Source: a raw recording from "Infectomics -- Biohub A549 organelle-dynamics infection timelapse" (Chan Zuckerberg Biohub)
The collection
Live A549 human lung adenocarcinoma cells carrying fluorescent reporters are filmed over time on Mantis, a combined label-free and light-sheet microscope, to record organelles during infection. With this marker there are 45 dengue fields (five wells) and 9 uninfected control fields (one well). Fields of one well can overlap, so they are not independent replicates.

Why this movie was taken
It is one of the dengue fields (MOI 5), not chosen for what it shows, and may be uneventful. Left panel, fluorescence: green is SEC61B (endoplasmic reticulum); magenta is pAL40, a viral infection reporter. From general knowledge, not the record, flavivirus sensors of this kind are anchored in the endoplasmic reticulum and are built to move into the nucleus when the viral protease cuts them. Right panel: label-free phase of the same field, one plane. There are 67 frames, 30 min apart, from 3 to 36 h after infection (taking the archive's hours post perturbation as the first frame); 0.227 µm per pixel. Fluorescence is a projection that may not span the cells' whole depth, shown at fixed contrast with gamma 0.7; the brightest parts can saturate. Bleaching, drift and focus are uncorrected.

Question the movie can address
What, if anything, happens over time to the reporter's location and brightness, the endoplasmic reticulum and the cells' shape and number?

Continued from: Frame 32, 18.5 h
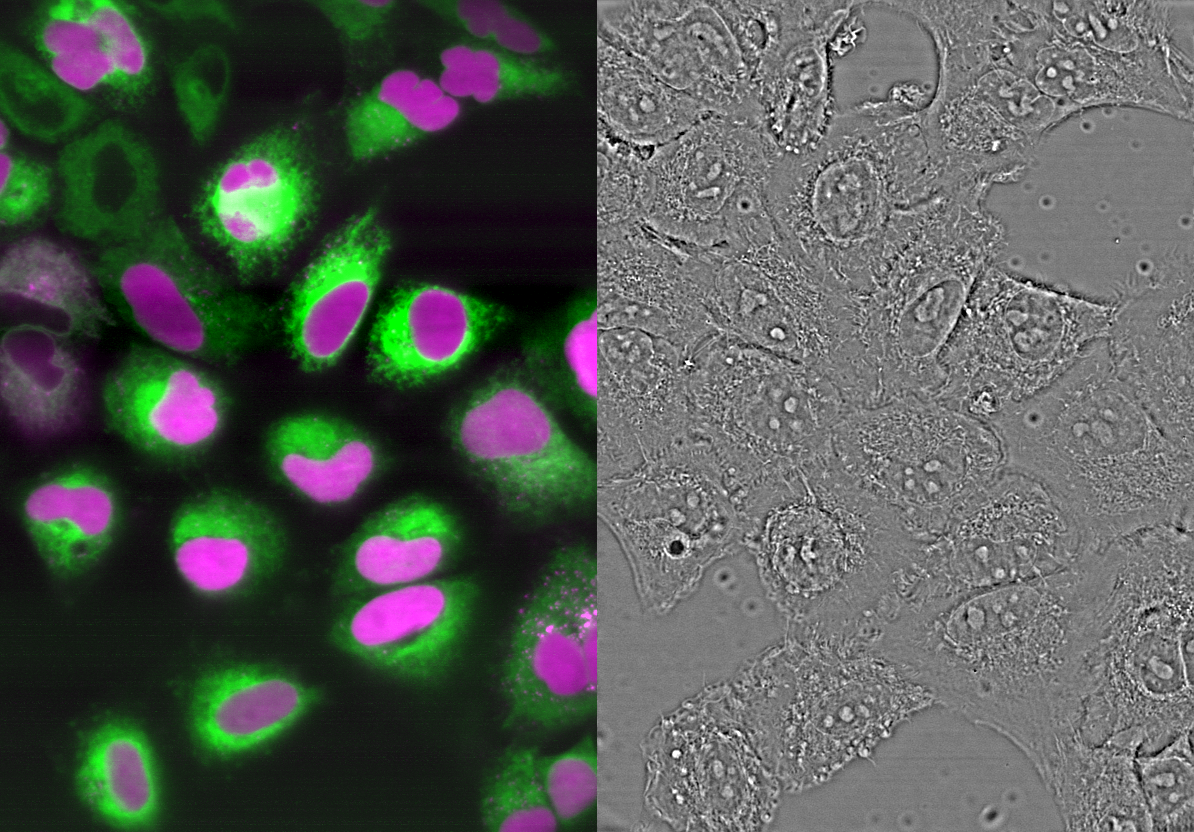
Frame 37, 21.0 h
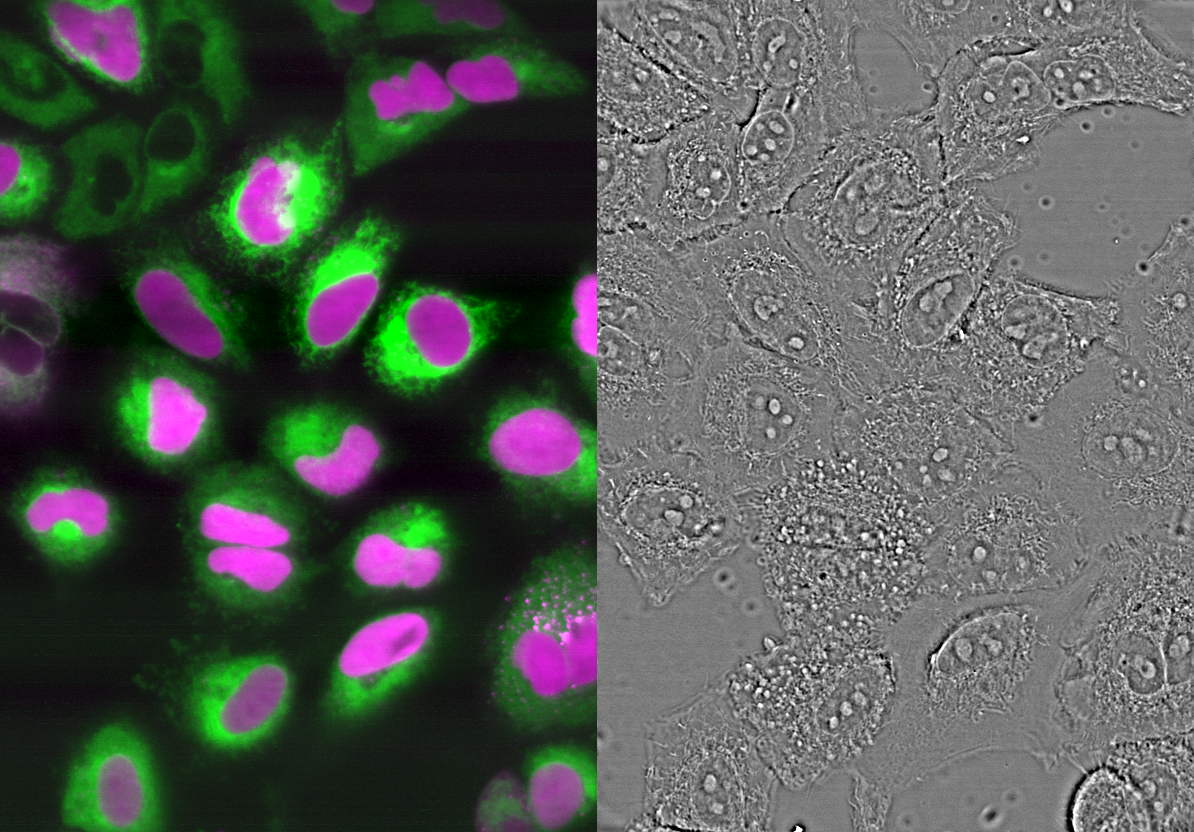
Cells with cleaved reporter keep dividing, showing that nuclear pAL40 and its cause do not prevent mitosis. The first responder itself now divides, some 13 h after its nucleus began to fill. Its bright nucleus compacts by 19.0 h. By 19.5 h pAL40 floods the rounded cell, including its ER-free centre, where phase shows a chromosome plate. Two daughters form by 20.0 h with nuclear import under way, and by 20.5 h their nuclei are bright again and their cytoplasm largely cleared. This repeats the release and re-import seen earlier. Another bright cell at the field's edge rounds by 21.0 h with diffuse reporter, probably entering mitosis.

In the notched daughter of the binucleate cell, the flanking nuclear signals come together into one nucleus beside the ER, supporting a folded or ER-covered nucleus over fragmentation. The slow responder brightens further, while the puncta-bearing pair keeps dark nuclei.

The new daughters and a neighbour fill with refractile granules after 20.0 h. Earlier daughters looked much the same as they respread, so blebs or surface folds left by division are the simplest reading for the pair; vesicles, lipid droplets or changes in cell height remain possible, especially in the undivided neighbour. All remain attached, with no sign of death.

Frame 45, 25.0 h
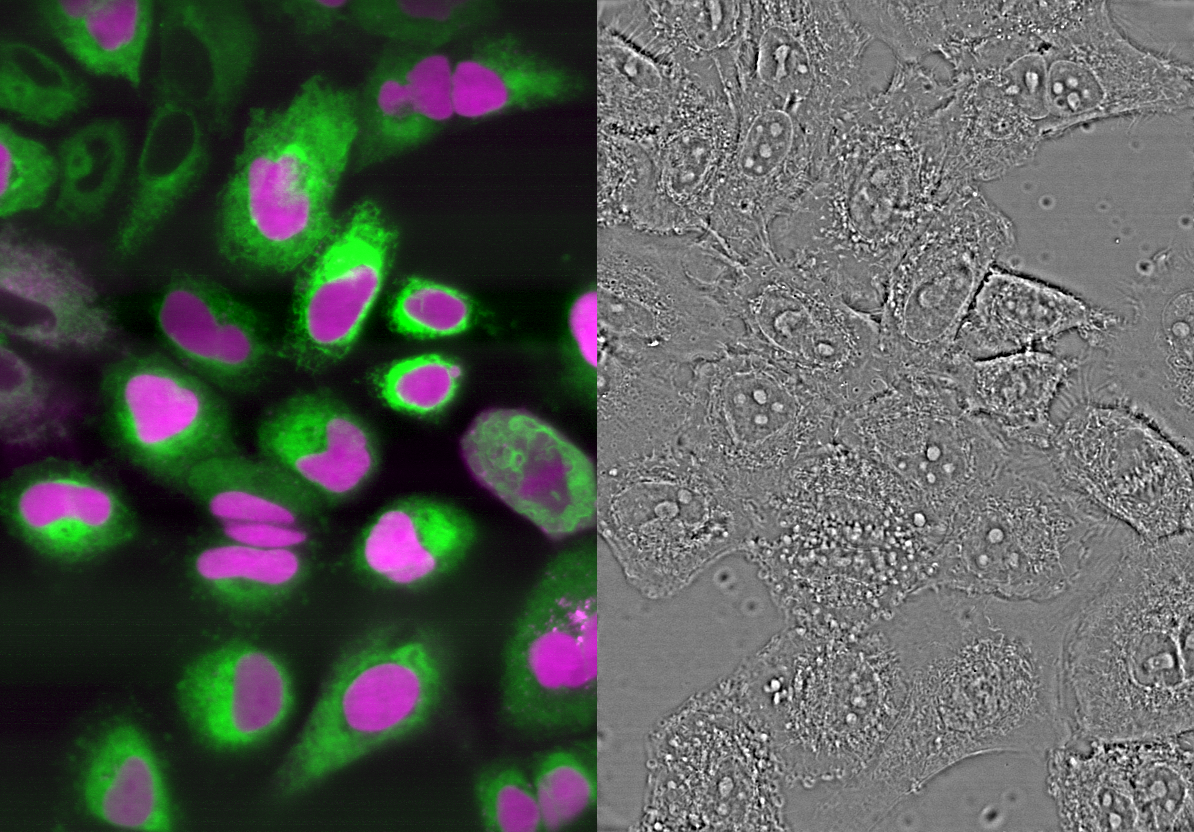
Responder cells continue to cycle, so neither cleaved pAL40 nor whatever drives its release stops division at this stage. A cell with bright perinuclear ER loses its nuclear reporter by 23.5 h as its SEC61B rearranges around an ER-poor centre. By 24.5 h it has two daughters, and by 25.0 h both nuclei are bright inside dense ER, again consistent with release and rapid re-import. A small reporter-filled body sits beside one of these nuclei, perhaps a micronucleus left by imperfect segregation. The slow responder, its nucleus now large and bright, shows the same dispersal at 25.0 h, so late accumulation does not bar mitotic entry either; the edge cell has already divided. The puncta-bearing pair still excludes reporter from its nuclei.

The ER and nuclear changes remain partly reversible. The notched daughter's dense juxtanuclear ER mass spreads outward by 25.0 h, which argues against irreversible ER collapse. Another notched nucleus looks two-lobed at 22.5–24.5 h, then appears continuous again. Between the granular daughters, one flattened nucleus becomes two overlapping bodies by 25.0 h; folding is plausible, but fragmentation cannot be excluded. No cell clearly dies.

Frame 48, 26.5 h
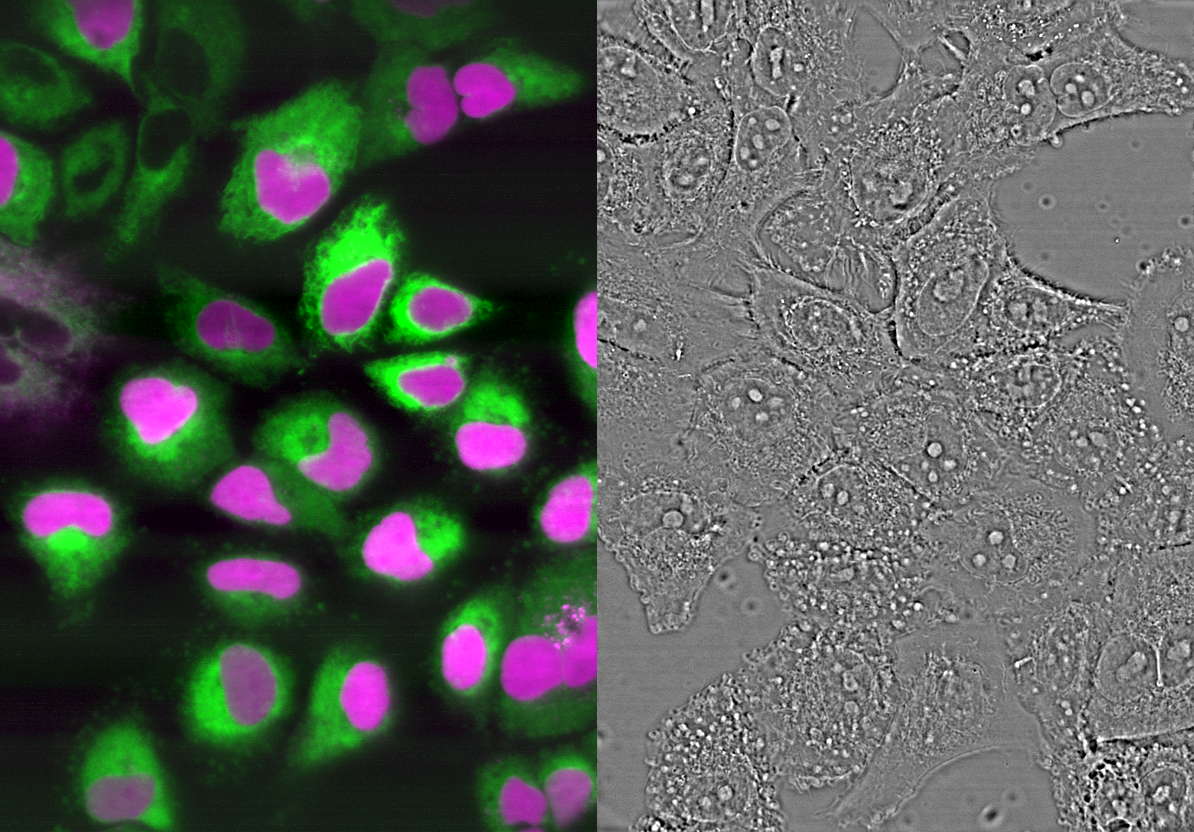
Two more responder cells complete mitosis, and they show how quickly cleaved pAL40 returns to the nucleus. In the large cell that had dispersed its reporter at 25.0 h, both daughter nuclei are already refilling at 25.5 h, while weak signal lingers in the cytoplasm and edge blebs; by 26.0 h the cytoplasm has largely cleared. The spread cell below loses its nuclear signal by 25.5 h, divides by 26.0 h and has bright daughter nuclei by 26.5 h. These rises again fit re-import, not fresh cleavage. One new daughter gathers SEC61B into a dense cap beside its nucleus within an hour of dividing, so this ER shape can follow post-mitotic reassembly and need not be viral.

The two overlapping bodies between the granular daughters become one continuous nucleus by 25.5 h, favouring folding over fragmentation. Another two-lobed nucleus becomes oval with a thin seam. The puncta-bearing pair still keeps dark nuclei, and no cell visibly dies.

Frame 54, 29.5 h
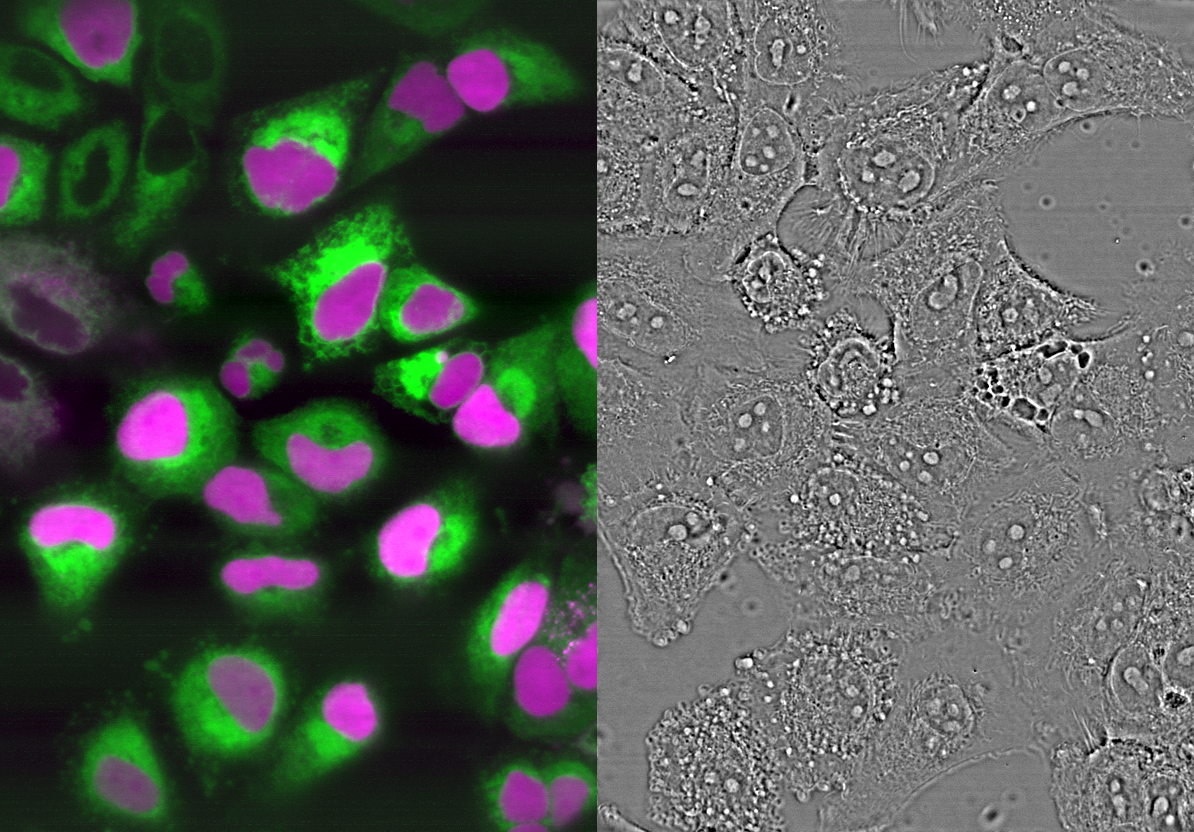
The first responder now dies in view, while most keep bright nuclear pAL40 and stay spread. The slow responder's daughter at the field's edge, bright and attached at 28.5 h, contracts on retraction fibres at 29.0 h. By 29.5 h its compact nucleus is gone, SEC61B is clumping and dim reporter fills rounded blebs. No daughters form, so death about 4 h after its birth is likelier than mitosis, though it is partly cut by the edge.

Others show stress-like changes. The cell whose nucleus had a thin seam loses its nuclear signal as it rounds at 27.0 h. By 28.0 h it has two small daughters that have already re-imported the reporter. Unlike earlier pairs, which flattened within about an hour, these stay compact, blebbed and granular at 29.5 h, and one nucleus separates into several lobes. Faulty chromosome segregation, poor re-adhesion or early apoptosis could explain this; virus-induced stress is possible but unproven.

A nearby ER-bright daughter develops large vacuoles from about 28.5 h. By 29.5 h its SEC61B is concentrated beside the nucleus, and the surrounding ER opens into a coarse mesh. The vacuoles could be dilated ER or endosomes. The small reporter-filled body beside its nucleus has been there since its division, so a micronucleus is likelier than a fresh bleb. The puncta-bearing pair stays spread with dark nuclei.

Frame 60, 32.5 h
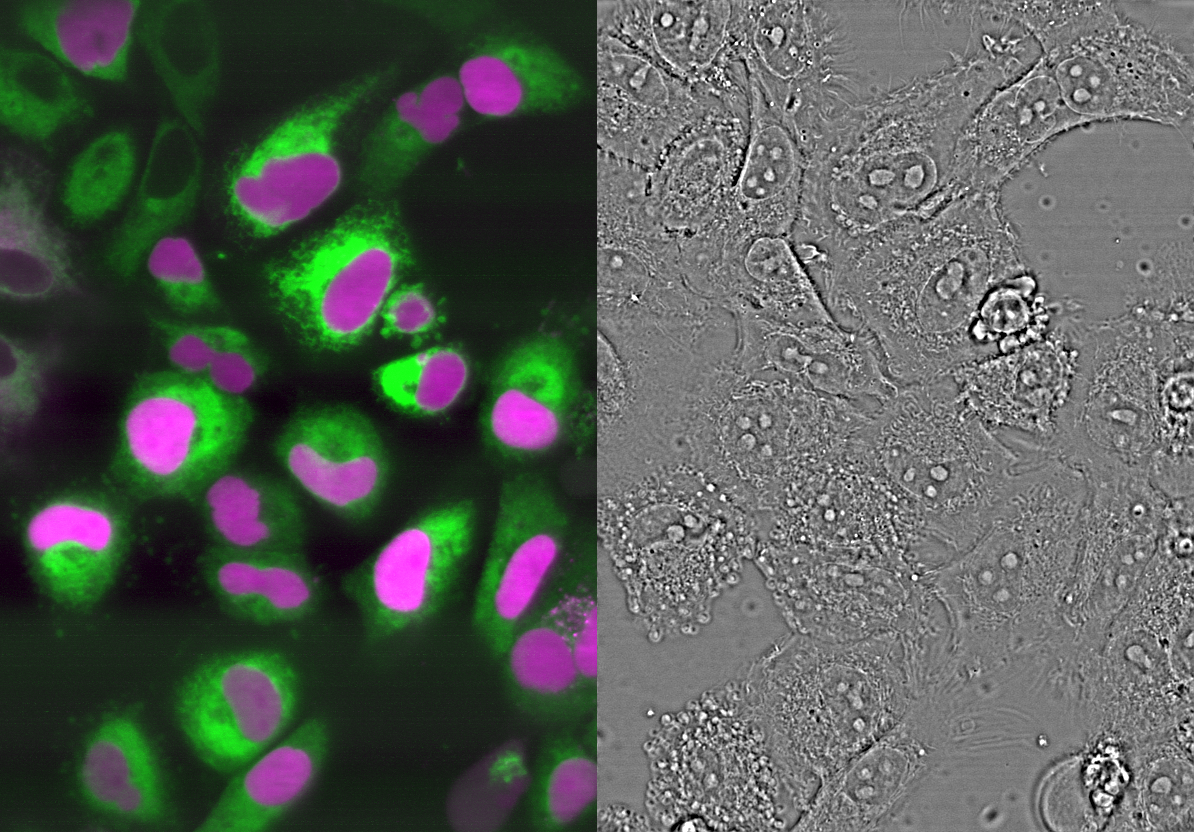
Responder deaths now follow one another, in two forms. At the field's side edge, one cell with a bright nucleus is spread at 29.5 h, contracts with ER blebs at 30.0 h and is broken into ER- and reporter-filled fragments by 30.5 h, as in apoptosis. Near the bottom edge, another swells from 30.0 h: dim pAL40 spreads through a balloon-like cell while SEC61B collapses into a clump over a granular core. Unlike mitosis, no daughters or nuclear refilling follow, so lytic death, or membrane failure after apoptosis, is likely. A large, very bright responder at the opposite edge is spread at 31.0 h, retracted on fibres at 31.5 h, and by 32.0 h is granular ER beside a dim reporter-filled bleb. The small ER-bright cell beside the open space collapses between 32.0 and 32.5 h around a shrunken nucleus that retains reporter, again as in apoptosis. Viral stress could drive all four, but infection remains unconfirmed.

Other stress eases, at least for now. The compact daughters respread by about 32 h, so my suggestion of early apoptosis was wrong; one keeps two joined nuclear lobes, favouring faulty division. The vacuolated cell loses its vacuoles by 31 h but keeps a dense ER cap, while another responder vacuolates from 30 to 31.5 h and looks spread again. Most responders stay spread and bright.

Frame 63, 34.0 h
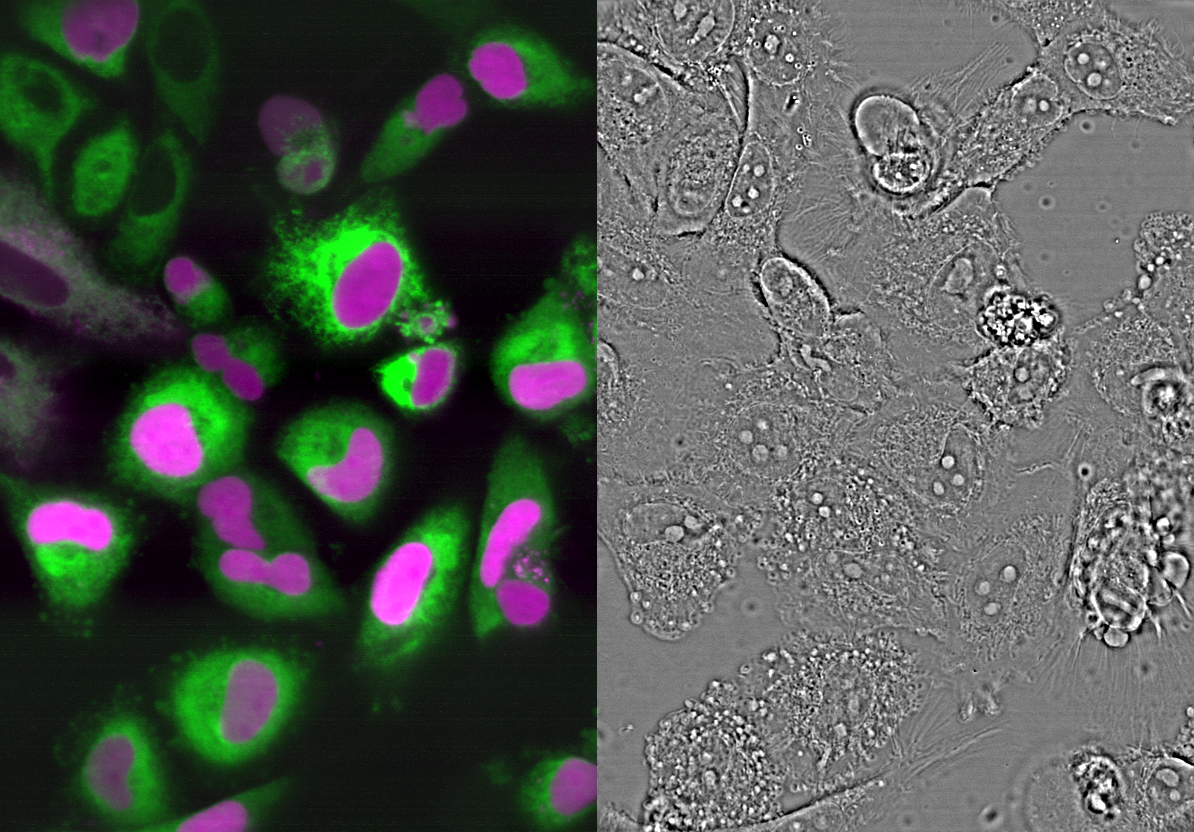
Death claims another responder, and this cell passes through its collapse within an hour. It is the ER-bright cell with a broad, notched nucleus that filled with vacuoles at 30–31.5 h, so that apparent recovery was brief, and the vacuoles may have been an early sign of injury. It is still spread at 32.5 h. By 33.0 h it has contracted, its nuclear pAL40 has dimmed and shrunk, and SEC61B has condensed around it. By 33.5 h a smooth balloon holding dim reporter bulges from a granular core. Mitosis would also release reporter, but there is no chromosome plate and there are no daughters, so loss of nuclear containment followed by membrane swelling in lytic death is likelier. Vacuoles do not always lead there: the other cell that vacuolated is still attached. The earlier apoptotic-looking neighbour breaks up further into reporter and ER fragments.

A puncta-rich cell near the field's edge abruptly retracts between 33.5 and 34.0 h, blebbing and pulling its nucleus smaller; it retains nuclear reporter, so this is probably early death or detachment rather than mitosis. The adjacent nucleus elongates and bends, perhaps deformed by that contraction. Most other responders stay spread, and the puncta-bearing pair keeps comparatively dark nuclei. Viral stress fits this clustering of deaths but is unproven.

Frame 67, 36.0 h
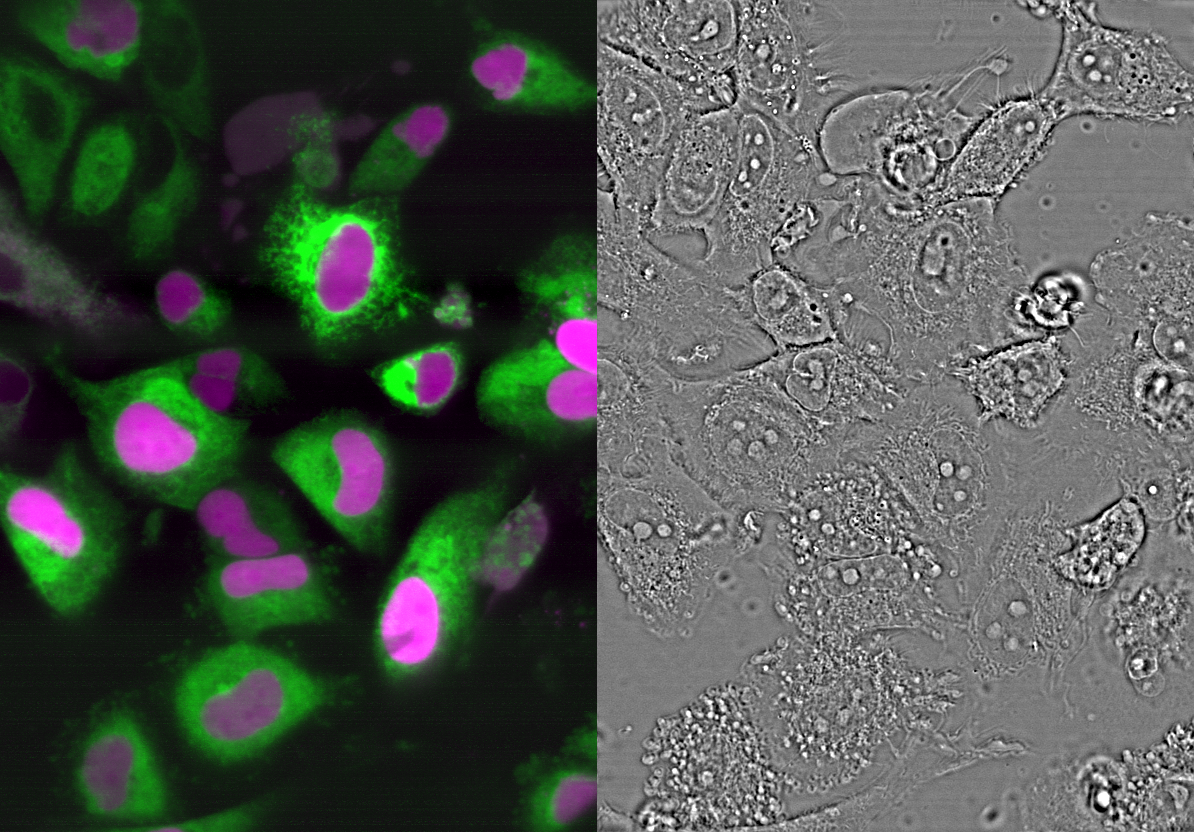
Two neighbouring cells die near the field's edge, extending the late cluster of responder losses to at least eight since 29 h. The cell with the bent nucleus is still spread at 34.0 h. By 34.5 h it has collapsed, its pAL40-filled nucleus shrunken and intensely bright and its SEC61B-labelled ER broken into blebs, as in apoptosis. By 35.0 h the compact nuclear signal is gone, and by 36.0 h dim reporter fills a smoother, swollen remnant, suggesting secondary membrane failure. I had blamed that bend on its neighbour's contraction, but it may have been an early sign of this cell's own death. The puncta-rich neighbour loses nearly all fluorescence by 35.0 h, leaving a granular remnant, which confirms death. The earlier ballooned cell expands and dims, consistent with dilution or leakage.

Surviving responders keep nuclear pAL40 and extended ER, while the puncta-bearing pair stays dark. Over the movie, asynchronous reporter relocation precedes scattered deaths. Three uninfected fields of this collection keep dark nuclei to 36 h, go on dividing and show no comparable run of deaths, while a field from another dengue well repeats both the relocation and the deaths. Protease-driven infection is therefore the best explanation, although no cell here was independently shown to be infected.

